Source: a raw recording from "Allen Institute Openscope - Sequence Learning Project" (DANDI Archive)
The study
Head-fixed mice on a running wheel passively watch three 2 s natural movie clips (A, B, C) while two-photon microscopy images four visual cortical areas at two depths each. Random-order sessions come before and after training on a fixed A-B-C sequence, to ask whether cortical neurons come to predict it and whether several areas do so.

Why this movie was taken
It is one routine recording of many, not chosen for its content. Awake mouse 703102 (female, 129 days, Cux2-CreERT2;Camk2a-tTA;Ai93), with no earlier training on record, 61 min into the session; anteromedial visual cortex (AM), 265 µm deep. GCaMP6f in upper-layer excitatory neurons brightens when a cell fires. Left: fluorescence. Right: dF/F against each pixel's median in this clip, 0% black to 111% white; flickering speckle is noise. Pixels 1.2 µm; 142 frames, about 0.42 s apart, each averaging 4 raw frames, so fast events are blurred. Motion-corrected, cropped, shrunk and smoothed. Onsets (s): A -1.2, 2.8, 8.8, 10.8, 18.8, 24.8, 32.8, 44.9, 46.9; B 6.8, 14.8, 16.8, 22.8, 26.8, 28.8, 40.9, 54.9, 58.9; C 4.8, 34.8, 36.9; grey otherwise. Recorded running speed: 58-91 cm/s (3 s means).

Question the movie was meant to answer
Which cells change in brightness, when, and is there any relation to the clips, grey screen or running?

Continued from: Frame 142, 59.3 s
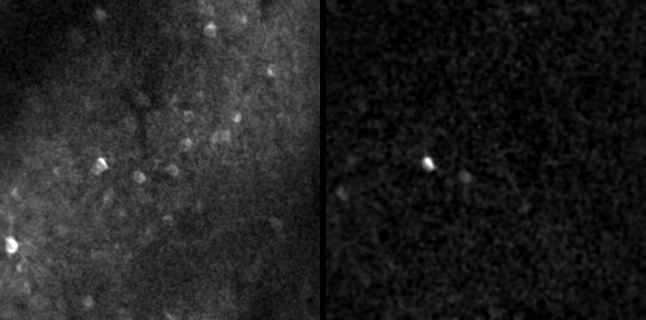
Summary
Excitatory neurons in upper AM combine visual input with behavioural state. GCaMP6f reports their spiking as calcium that rises quickly and clears over about a second or longer. Here they fired sparsely, in brief, staggered bursts.

The left-hand cell of the touching pair right of centre was the most reliable. It was active in all nine A presentations, usually peaking 0.4-0.9 s after onset (for example 9.3, 11.4, 19.4, 25.2, 33.7, 45.4 and 48.0 s), and was near baseline soon after A ended.

Left of centre, two touching neurons behaved differently. The left one fired after A gave way to grey all four times (1.3, 13.5, 21.5 and 49.2 s). The right one fired 0.3-0.4 s into four Bs (15.1, 17.2, 41.2 and 59.3 s).

Other strong bursts came in grey or near clip changes (1.7, 21.5, 31.5, 39.1, 43.3 and 57.2 s). AM was almost silent from 51.7 to 55.1 s. A field-wide glow at each B was equally strong in dark and bright tissue, so it was probably screen light rather than calcium.

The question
Largely answered for a few cells. Single neurons changed brightness, mostly at different times. One has a convincing relation to clip A and no response in any B.

Two cells are linked to B but unreliable. A lower-edge cell peaked 1.0-1.2 s into five of eight complete Bs, and the right-hand cell of the left-of-centre pair answered four of nine. The A neuron's right-hand partner fired near the end of two C clips (6.7 and 37.0 s) but not the third, so a C response is only possible.

Grey contained both strong bursts and silence. Running was always fast, and the number of active cells showed no clear relation to speed; the silence shows only that running alone did not evoke bursts. Single spikes would often be missed, since even two-spike events are detected only about a quarter of the time in this mouse line under ordinary population imaging (PMC8060029). In other mice, AM activity during visual stimulation falls on average with running (PMC8967903). One untrained recording cannot address prediction.

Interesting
1. Touching neurons fired independently. The A neuron's partner fired near the end of C, and of the two left-of-centre neighbours one followed the end of A and the other the start of B. Neighbours may receive different inputs. The separation is fairly secure; their tuning is less so. Many repeats with neuropil correction, then paired recordings, would test this.

2. The left-of-centre neuron may signal the change from A to grey: it fired within 0.7 s at four of four, but at one of three changes from B to grey, one of two from A to C, and neither from A to A. Confidence is moderate, because it also fired late in grey (14.7 and 22.7 s) and inside one A (45.4 s). A separate central neuron burst around several clip ends (10.9, 21.0, 25.2, 43.3 and 57.2 s), often starting before the change. Varying clip length and final frame would separate offset from late-clip drive.

3. Calcium outlasted bursts very differently: dendrites often darkened within a second, while the upper-left soma took about 4-5 s and the upper-edge soma about 8 s. Thin processes clearing first is expected; the slow somata could reflect trailing spikes, heavy calcium loading or strong buffering by the indicator. The difference is clear, its cause is not. Simultaneous cell-attached recording and faster imaging would decide.

